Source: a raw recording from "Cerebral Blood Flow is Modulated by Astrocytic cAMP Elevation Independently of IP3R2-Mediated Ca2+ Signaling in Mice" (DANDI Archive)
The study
The authors ask whether a rise in cAMP in mouse cortical astrocytes, which wrap the brain's blood vessels, changes vessel diameter, and whether this needs calcium release through the IP3 receptor type 2. Other recordings in the collection use a light-activated cyclase, IP3R2 knockouts or startle.

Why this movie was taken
It is one of several whisker-stimulation recordings (30 s, 1 min or 2 min), which serve as comparisons; it was not chosen for what it shows. A male C57BL/6j mouse, about 20 weeks old, was given 30 s of whisker stimulation; the start time is not stored. Somatosensory cortex is seen from above with a one-photon macroscope (560 nm excitation). Astrocytes express Pink Flamindo, which brightens as cAMP rises; vessels are dark and single cells are not resolved. Left: fluorescence at fixed contrast, not corrected for bleaching. Right: smoothed change from the first 40 s, after removal of each pixel's slow trend (mid-grey none, white +2%, black -2%); very slow changes may be lost with the trend. The clip runs 0-636 s in 160 frames, 4 s apart, each averaging 10 raw frames (about 2 s at 5 Hz). Blood volume, movement and bleaching also alter brightness; motion was not corrected. The spatial scale is not recorded. Whether this mouse was awake or anaesthetised is not stated.

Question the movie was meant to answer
Does astrocytic cAMP indicator brightness change around whisker stimulation, and if so when, where and in which direction?

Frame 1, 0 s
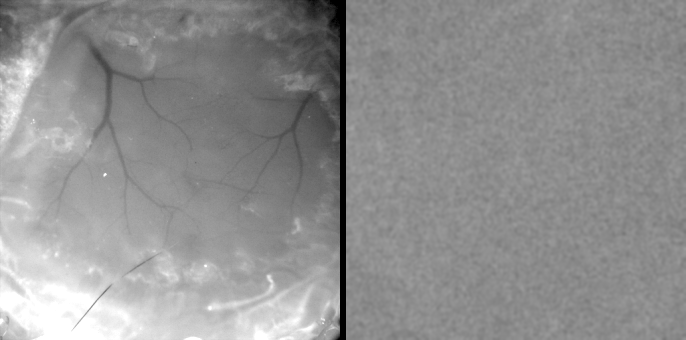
Astrocytes of the somatosensory cortex are at their reference state, with no regional cAMP change yet: the change map is even, with only fine grain, and lies about 0.2% above the baseline average everywhere. This frame is within the 40 s baseline, so a map near zero is partly expected and says nothing about the absolute cAMP level.

The astrocytes tile the cortex, wrapping synapses with fine processes and vessels with endfeet. Their Pink Flamindo gives the diffuse glow between the vessels, pooled over many cells and depths. Two trees of surface vessels branch across the window and taper toward its middle; they look dark because haemoglobin absorbs the light and they lack the sensor. The brighter, patchy rim is probably window edge or overlying tissue rather than high cAMP.

Whisker deflection normally excites barrel cortex through the thalamus and locally raises blood flow. From other work, noradrenaline raises astrocytic cAMP through β-adrenergic receptors when its release is prolonged (PMC6981284); soluble adenylyl cyclase is another source. A sensory response might therefore stay local, whereas arousal could act across the cortex. The test is whether indicator brightness rises or falls; added blood would absorb more light and could mimic a cAMP decrease or mask a rise.

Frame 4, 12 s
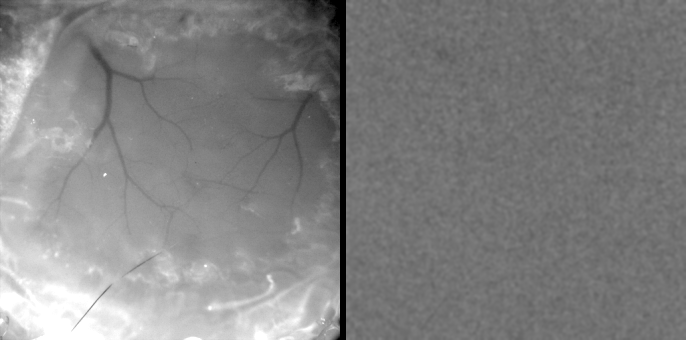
The astrocyte layer shows no localised cAMP response in these 12 s. The indicator signal slips by about 0.4% almost equally everywhere: the map is slightly above mid-grey at 0 and 4 s, then slightly below it by 8 s and a little lower, about -0.2%, at 12 s.

A barrel-cortex response should instead make a patch, and a change in blood volume would probably follow the vessels or their territories. Neither pattern appears, and the main surface vessels keep their calibre. The drop extends over the rim too, where the signal may not come from cortical astrocytes, so a change in excitation light or leftover early bleaching is the likelier cause. A cortex-wide fall in cAMP or a diffuse rise in blood volume cannot be excluded. All of this lies within the reference period, so it shows how much the baseline wanders: later uniform shifts of this size will be weak evidence for signalling.

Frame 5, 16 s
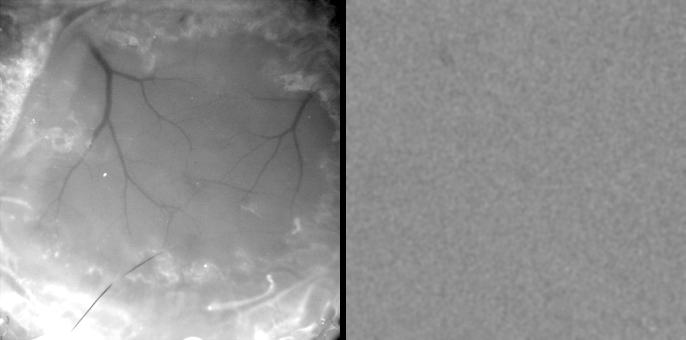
The astrocyte layer still shows no regional cAMP response, but its pooled signal reverses: the map goes from about 0.2% below reference at 12 s to about 0.2% above it at 16 s, almost equally over cortex, vessels and rim. Bleaching cannot undo itself this fast, so leftover bleaching, which I offered for the earlier drop, is now unlikely as its main cause. Flicker in the excitation light fits best, because it would scale every part of the field alike.

A synchronous cAMP rise is a weaker reading. Noradrenaline could reach astrocytes across the cortex, but the signal would probably build over several seconds and be weaker at the rim. A brief fall in blood volume would also brighten tissue, though probably unevenly around the vessels, and the main surface branches keep their calibre. The baseline therefore spans nearly half a percent from trough to peak, so a convincing response must be larger, sustained or localised.

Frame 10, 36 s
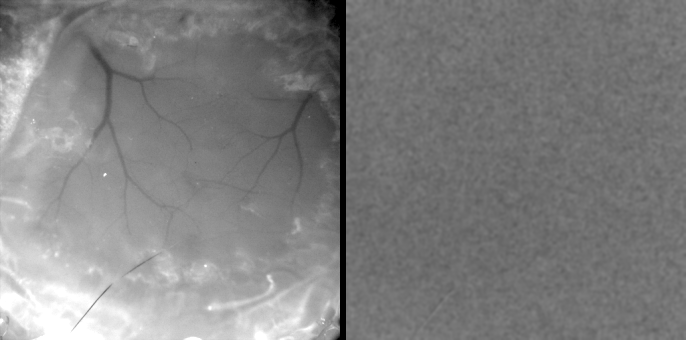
Astrocytes still show no regional cAMP response. Their pooled Pink Flamindo signal falls from about +0.2% at 16 s to slightly below reference at 24 s, recovers to around or just above zero at 28-32 s, then drops to roughly -0.25% at 36 s. The last drop takes only one 4 s step and reaches cortex, vessels and rim together. Repeated reversals on this scale favour fluctuating excitation light over a cAMP fall, which would require coordinated cAMP breakdown or reduced synthesis across the cortex. A diffuse rise in blood volume remains possible, but no vascular territory stands out and the surface vessels keep their visible calibre.

The upper main trunk is faintly dark around 16 s and faintly light around 28-36 s, by about 0.1%, close to the noise. The trace is even across the vessel rather than a light-dark pair along its edges, so slight changes in the blood are a better guess than movement. A thin line along the dark fibre at the rim at 36 s does look like a tiny displacement. This interval still lies within the reference period.

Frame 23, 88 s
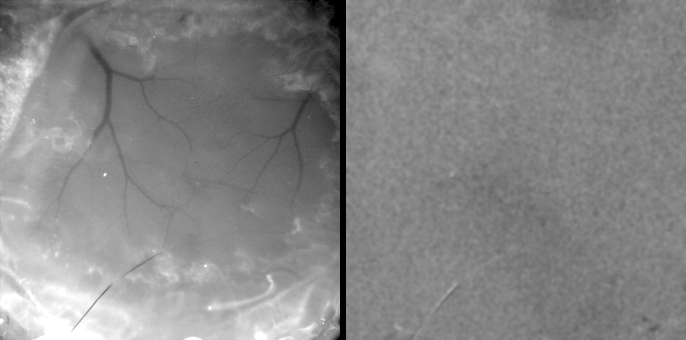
The cortex now shows its first regional change, and it looks vascular. Between 64 and 68 s a broad patch between the two vessel trees falls below the surrounding tissue; it stays about 0.15-0.2% lower to 88 s, even though the pooled signal, low at 52-72 s, has risen back with the rim. A flickering lamp would not leave such a patch.

At the same 68 s sample the main trunk, its branches and the other tree lighten, by about 0.3% in the upper trunk, and then even out by 88 s. The lightening is even across each vessel without the light-dark edges that movement leaves on the fibre at the rim, and vessel width does not measurably change. Better-oxygenated blood in veins would do this, since absorption by blood varies with its oxygenation as well as its volume (PMC12119086).

Local functional hyperaemia is therefore the likeliest cause: added capillary blood absorbs excitation and emission light and dims the patch. A real cAMP fall in these astrocytes remains possible. The start of whisker stimulation is not stored, but vessels also lighten by 68 s in five other whisker-stimulation recordings, and a 1 min recording of this mouse repeats the same patch. A whisker response, begun probably around 60 s, is thus likely. Astrocytes show no local cAMP rise.

Another patch darkens at the far window edge from 72 s, reaching 0.3-0.4% by 84-88 s; its tissue source is uncertain.

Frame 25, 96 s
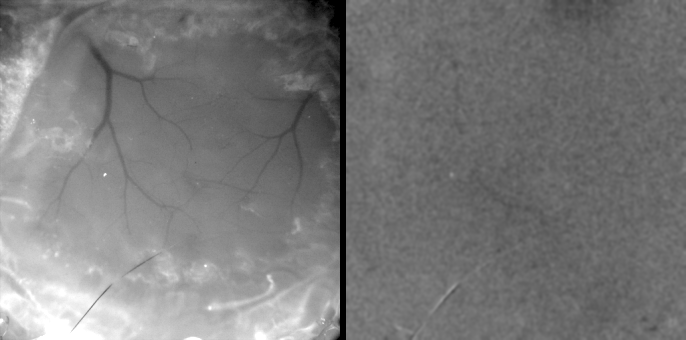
The cortex now shows dark vessels within its local change. A distal branch of the main tree, running through the patch between the vessel trees, has been darkening since about 84 s and forms a clear thin line by 96 s; the main trunk, light at 72-80 s, is now barely darker than its surroundings. Astrocytic cAMP is unlikely to draw such a line, because the vessel lumen carries no sensor. More blood in this branch would, through slight dilation; if it is a vein, less oxygenated blood could too. No calibre change is visible directly. The fibre keeps its displacement trace, but the branch darkens evenly across its width, so movement is an unlikely cause.

The broad patch persists at 92 s but is weaker and less distinct at 96 s, which supports blood as part of its cause without ruling out a cAMP fall. If stimulation began near 60 s, 30 s of it would have ended near 90 s, which would fit a patch that starts to clear now. The pooled signal drops from slightly above reference to roughly -0.3 to -0.4%, within the earlier swings and across the rim, so it is weak evidence for signalling. The far-edge patch remains, at nearly 0.4%. No local cAMP rise appears.

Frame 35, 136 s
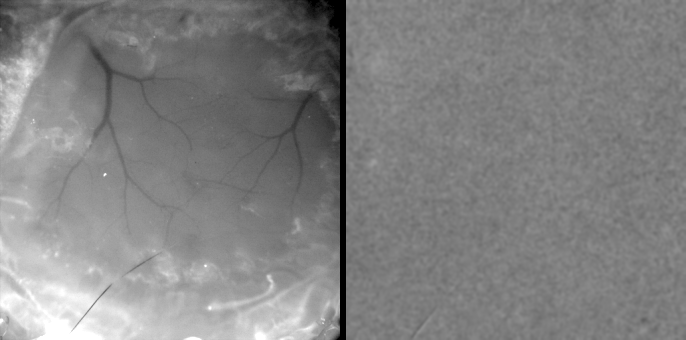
The cortical vessels return toward their earlier state. The broad dark patch has nearly merged into its surroundings by 104 s, but the main trunk is clearly dark from 100 s and, with its distal branch, stays darker than neighbouring tissue until about 120 s; both are barely traceable at 124-128 s and gone by 136 s. Larger vessels thus outlast the tissue change. The darkening, about 0.15-0.2%, is even across each vessel and vessel width does not measurably grow, so less oxygenated blood in a draining vein, as flow falls back after stimulation, fits somewhat better than slow emptying of a widened vein. Whether this tree is venous remains a guess. In the 1 min recording of this mouse the same tree darkens about 30 s later, as expected if the dark phase follows the end of stimulation.

Movement is an unlikely cause: the fibre's displacement trace fades by about 112 s and is weakly reversed at 124-136 s, on a different course from the vessels. The far-edge patch fades more slowly and is almost gone by 136 s, its source still uncertain.

Astrocytes show no delayed local cAMP rise as the vascular signal clears. The pooled signal's return from about -0.3% at 128 s to near zero at 136 s is uniform and within the baseline swings. A small cAMP fall beneath the earlier patch remains possible.

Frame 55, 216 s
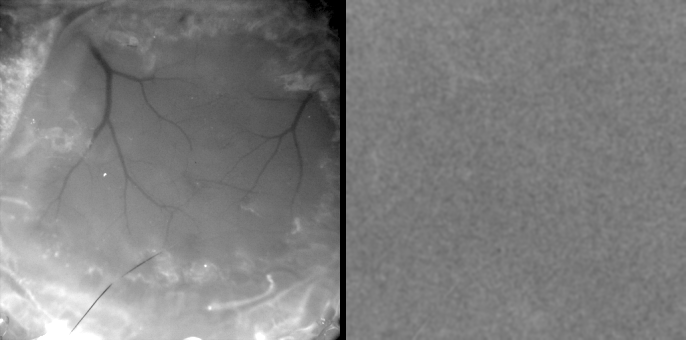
The main vascular tree lightens a second time, while the astrocytes show no local cAMP response. From about 140 s the first side branch, and by 156-172 s also the trunk and the vessels below its fork, stand roughly 0.1-0.2% above neighbouring tissue; the trunk evens out by about 190 s, and a faint trace remains or returns on the side branch and upper trunk at 216 s. The trace is even across each vessel, so it reflects the blood more probably than movement. Slightly better-oxygenated blood in veins, or less blood, could cause it, perhaps as a late swing after the dark phase. It is weaker and slower than the lightening at 68-76 s, and neither the broad patch nor the dark line along the distal branch returns. The earlier tissue dimming was therefore a single episode up to this point.

Astrocytes show no delayed local Pink Flamindo rise. The pooled signal is slightly higher at 148 s and again at 188-204 s, then lower at 216 s, but each shift is 0.1-0.2% and also reaches the rim, so fluctuating excitation light remains the likelier cause. A slow cAMP rise over minutes could have been removed with the trend. A small light spot at the rim at 188-204 s lies outside clear cortex, so I would not assign it to astrocytes.

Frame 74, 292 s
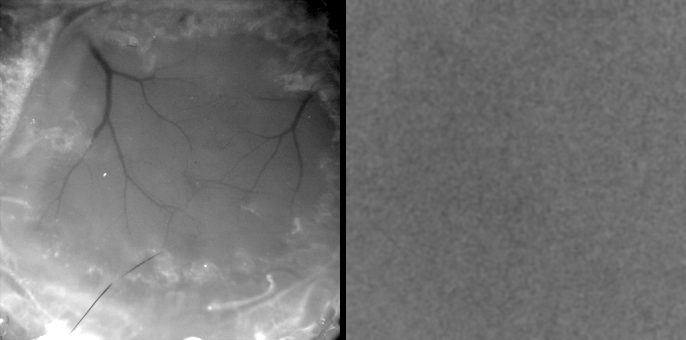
The cortex drifts into a broad, shallow dimming without a clear local cAMP response. Pooled Pink Flamindo brightness rises slightly to 256-260 s, then falls over about half a minute to roughly -0.35% at 292 s, the last 0.15% of it in a single 4 s step. That is no deeper than earlier swings and extends to the rim at about four-fifths of the size, so excitation drift remains the likeliest cause.

The central cortex between the vessel trees stays within about 0.05% of the tissue around it, which is near the noise and well short of the 0.15-0.2% patch at 68-88 s. A small diffuse blood-volume rise or weak astrocytic cAMP fall could still contribute to the slightly deeper dimming of cortex than rim, but nothing here marks the start of a second vascular episode. The upper main trunk is faintly dark at 240 s and perhaps again at 292 s, by no more than its usual fluctuation; no calibre change is visible. Astrocytes still show no local rise.

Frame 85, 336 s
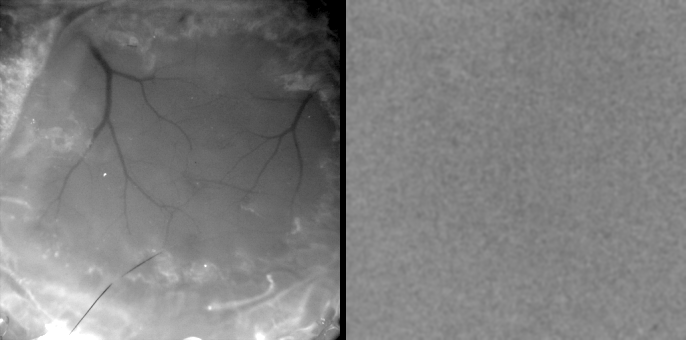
The cortex develops no second vascular episode, and its shallow dimming lifts to around reference by 336 s. Recovery is uneven: the pooled signal rises at 300 s, dips at 308 s, rises at 312 s, dips again at 320 s, then climbs. Reversals within 4-8 s that reach the rim favour fluctuating excitation light over cAMP made and broken down in step across the astrocyte layer.

The upper main trunk and the start of its side branch carry a faint light trace at 320-332 s, by about 0.1%. It is even across the vessel, so slightly better-oxygenated or less blood is a better guess than movement, although the fibre also shows a weak displacement trace over 300-332 s. No tissue patch accompanies it.

At 328-336 s the central cortex lags the tissue on the main-trunk side by about 0.05%. A little extra blood or weakly lower astrocytic cAMP could do this, but the contrast is near the noise. A small edge patch also darkens at 336 s, its tissue source uncertain. Astrocytes show no localised Pink Flamindo rise.

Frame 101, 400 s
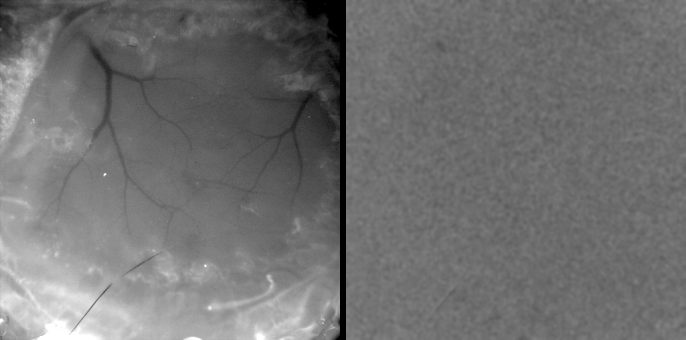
The upper main trunk changes briefly on its own, while the astrocytes show no local cAMP response. It is faintly light at 376-388 s, strongest at 380 s by about 0.2%, and its uppermost stretch is faintly dark at 400 s. The light phase is even across the vessel, so less or better-oxygenated blood explains it better than movement; the dark phase is near the noise, and the fibre's displacement trace at 400 s leaves slight movement possible there. The light-then-dark order resembles 68-100 s, but no tissue patch or clear dark distal branch accompanies it, so a repeat of that episode is not supported. No calibre change is visible.

Pooled Pink Flamindo brightness is slightly above reference at 348-356 s, below it by 368 s, partly recovered at 380 s and about -0.3% at 400 s. The centre shows no consistent difference from the trunk-side tissue, and the dimming reaches the rim, so fluctuating excitation light remains likelier than coordinated astrocytic cAMP loss. A small diffuse blood-volume rise cannot be excluded.

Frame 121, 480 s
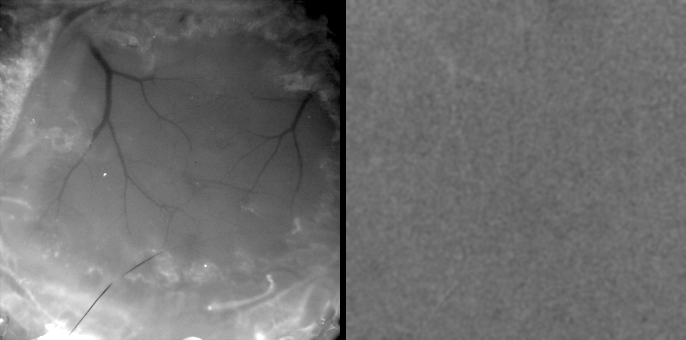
The main vascular tree lightens again at 480 s, while the astrocytes still show no local cAMP response. The trunk, its first side branch and the fork below carry a faint trace, about 0.1-0.15%, more extensive than the short upper-trunk changes before it and weaker than that of 68-76 s. It is even across the vessels, so movement is unlikely; better-oxygenated blood, if the tree is venous, or slightly less blood could cause it. The upper trunk has already alternated, faintly dark at 412-428 s, light at 440 s and dark at 452 s. Only the last is lopsided across the vessel, so slight movement may contribute there. Small irregular fluctuations in the blood of this tree thus occur without any patch in the tissue, and a second episode like that of 68-96 s is not supported. No calibre change is visible.

Pooled Pink Flamindo brightness rises from about -0.3% at 400-412 s to around or slightly below reference by 440-452 s, then falls to about -0.3% at 480 s. Both shifts reach the rim and stay within earlier swings, so fluctuating excitation light remains likelier than coordinated cAMP changes; diffuse blood-volume changes cannot be excluded.

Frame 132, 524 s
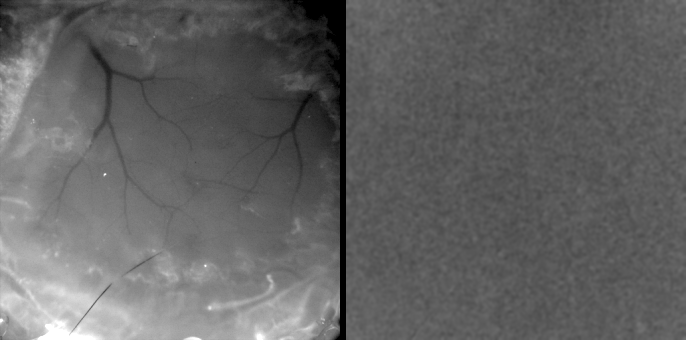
The main vascular tree keeps its faint light trace to about 492 s and then loses it. The upper trunk and first side branch stay roughly 0.1-0.2% above neighbouring tissue at 484-492 s and fade over the next several seconds, most slowly in the side branch. The trace is even across the vessels, which fits slightly better-oxygenated or less blood returning to its usual state. The trunk may look faintly dark in single samples from 508 s, but on average it does not differ from its usual fluctuation, so a dark phase like that of 100-120 s is not supported. No calibre change is visible.

Astrocytes show no local Pink Flamindo rise. The pooled signal falls unevenly to roughly -0.6% at 524 s, slightly deeper than earlier swings. It reaches the rim at nearly the same size, about -0.55%, and the central cortex stays within a few hundredths of a percent of the trunk-side tissue, both of which favour fluctuating excitation light. Diffuse extra blood or a weak cAMP fall could contribute a little; no distinct patch like that of 68-88 s forms.

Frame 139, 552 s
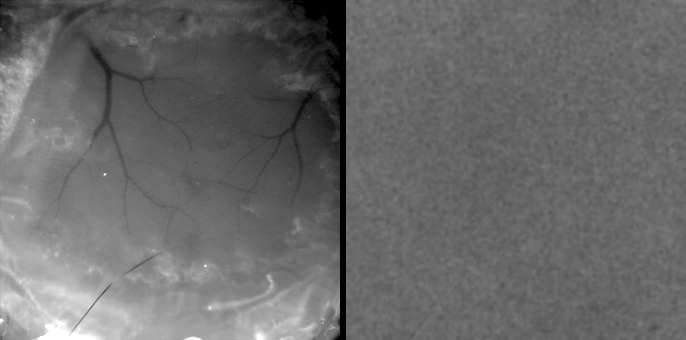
The cortex recovers partway from its deepest dimming, with no local astrocytic cAMP response. Pooled Pink Flamindo brightness stays near -0.6% at 528 s, rises to about -0.4% by 536 s, dips to -0.5% at 548 s and is back near -0.4% at 552 s. The rim follows every step to within a few hundredths of a percent, so fluctuating excitation light remains likelier than cAMP being rebuilt in step across the astrocyte layer.

The main trunk may be faintly dark at 528-536 s, by less than 0.1%, and cannot be traced by 552 s. A small excess of blood draining away or slightly less oxygenated blood would fit, but the trace is near the noise and no calibre change is visible. The fibre shows no clear displacement here.

The central cortex does not differ measurably from the trunk-side margin, and no bounded patch like that at 68-88 s forms, so a second vascular episode remains unsupported.

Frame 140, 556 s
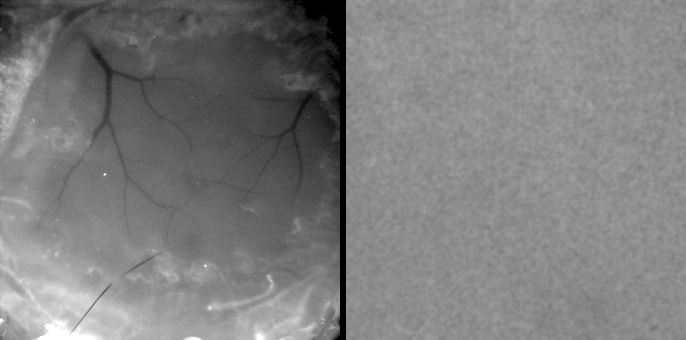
Astrocytes across the cortex show no local cAMP response. Their pooled Pink Flamindo signal jumps from about -0.4% at 552 s to about +0.25% at 556 s, the largest single-step change so far, and the rim rises with the cortex. For cAMP to do this, astrocytes throughout the window would have to make it in step within 4 s, and tissue at the rim would have to match them. A sudden fall in blood volume would probably brighten vascular territories unevenly, yet no vessel tree or bounded patch stands out and the surface vessels keep their visible calibre. Fluctuating excitation light fits best.

Because the offset vanishes in one step, most of the remaining dimming before it was probably also light rather than blood or cAMP. The central cortex is no darker than its surroundings beyond the noise, so any local contribution must be very small. A cortex-wide, arousal-driven cAMP rise would gain support only if the brightness lasted.

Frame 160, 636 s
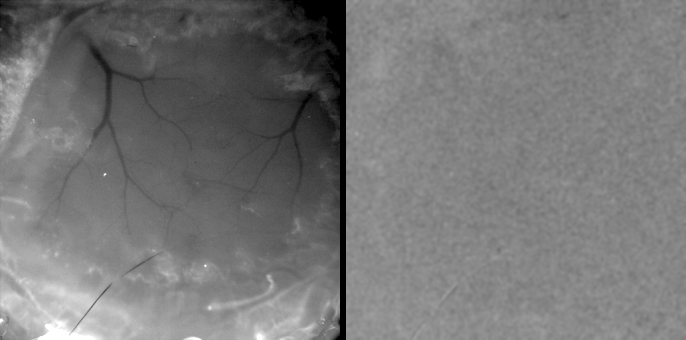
The astrocyte layer ends the recording near its reference state, without a local cAMP response. The jump at 556 s does not last: pooled Pink Flamindo brightness is back near or just below zero by 568 s, then wavers by 0.1-0.2% to 636 s, with the rim following. That removes the support an arousal-driven cAMP rise would have needed and favours fluctuating excitation light.

The main tree is faintly light again at 560-588 s, first in the upper trunk and then in the trunk and its side branch, by about 0.1%, with no tissue patch. The upper trunk may look dark at 624-636 s, but within its usual fluctuation, and the fibre shows a weak displacement trace at the end. No calibre change is visible.

Across the recording, astrocytes show no convincing local cAMP rise. The clearest regional event remains the dimming from 68 s and its darker vessels until about 120 s, probably blood, though a small cAMP fall could be hidden in it. The stimulus time is not stored, but vessels lighten at the same time in five other whisker-stimulation recordings, so this event is probably the whisker response. A minutes-long cAMP change could have gone with the trend.

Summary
Astrocytes tile the cortex and wrap its vessels, so their Pink Flamindo reports cAMP pooled over many cells, seen through blood that absorbs light. For most of the recording the astrocytes show no regional change. Their pooled signal swings by a few tenths of a percent, reaching about -0.6% at 524-528 s and jumping to about +0.25% at 556 s. The rim follows these swings at nearly the same size, so fluctuating excitation light is their likeliest cause.

The clearest regional event starts at 68 s, when a broad patch of cortex between the vessel trees dims by 0.15-0.2% while the vessels of both trees lighten. The patch weakens by 96 s, as a distal branch and then the trunk darken, and has nearly merged with its surroundings by 104 s. The vessels stay dark until about 120 s, and the main tree is lightly bright again at about 140-188 s. Changed blood volume and oxygenation probably explain this, though a small cAMP fall could be hidden in it. Later trunk changes, including 320-332, 380, 480-492 and 560-588 s, are fainter and lack a distinct patch.

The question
The movie answers this partly. Astrocytes show no convincing local Pink Flamindo rise. The one clear regional change is a decrease of 0.15-0.2% between the vessel trees, from 68 s to about 100 s; the 88 s frame shows the patch, and 96-120 s shows the darker vessels. Its vascular component favours blood over a cAMP fall. The stimulus time is not stored, but vessels lighten by 68 s in five other whisker-stimulation recordings, and a 1 min recording of this mouse repeats the patch for longer. The patch is therefore probably a whisker response, with stimulation at roughly 60-90 s. The pooled signal also rises by about 0.4% between 64 and 76 s, and several other recordings show a rise near this time, but the rim shares it and swings of this size occur elsewhere, so it does not establish a cortex-wide cAMP response or exclude one. In other work, 10 s air puffs did not raise astrocytic cAMP detectably, whereas 30 s of noradrenergic axon stimulation did (PMC6981284). Raw cortical brightness falls by about 11% from start to end, probably through bleaching, and detrending may have removed a slow cAMP change.

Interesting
1. The tissue patch clears by about 104 s, but the vessels stay dark until about 120 s; in the 1 min recording of this mouse the dark phase comes about 30 s later. Less oxygenated blood in draining veins after stimulation ends could do this, or slow venous emptying. Confidence is high for the order and low for the cause. Test: image haemoglobin at two wavelengths and identify veins by flow direction.

2. The main trunk goes from light at 68-80 s to dark by 100 s, then light again at about 156-188 s. The changes are even across the vessel and its width does not measurably change, so movement and narrowing are unlikely; veins carrying first more, then less, oxygen would fit. Confidence is moderate for a change in the blood and low for oxygenation. Test: measure calibre and oxygenation together.

3. A patch at the far window edge also darkens, from 72 s to 0.3-0.4% by 84-100 s, and has almost faded by 136 s; it recurs in the 1 min recording. It could be a second active region or a wider arousal-linked blood change, but its tissue is uncertain. Confidence is high that it is tied to the stimulation period and low for its cause. Test: map the barrel field, record pupil and movement, and repeat with a cAMP-insensitive fluorophore in astrocytes.

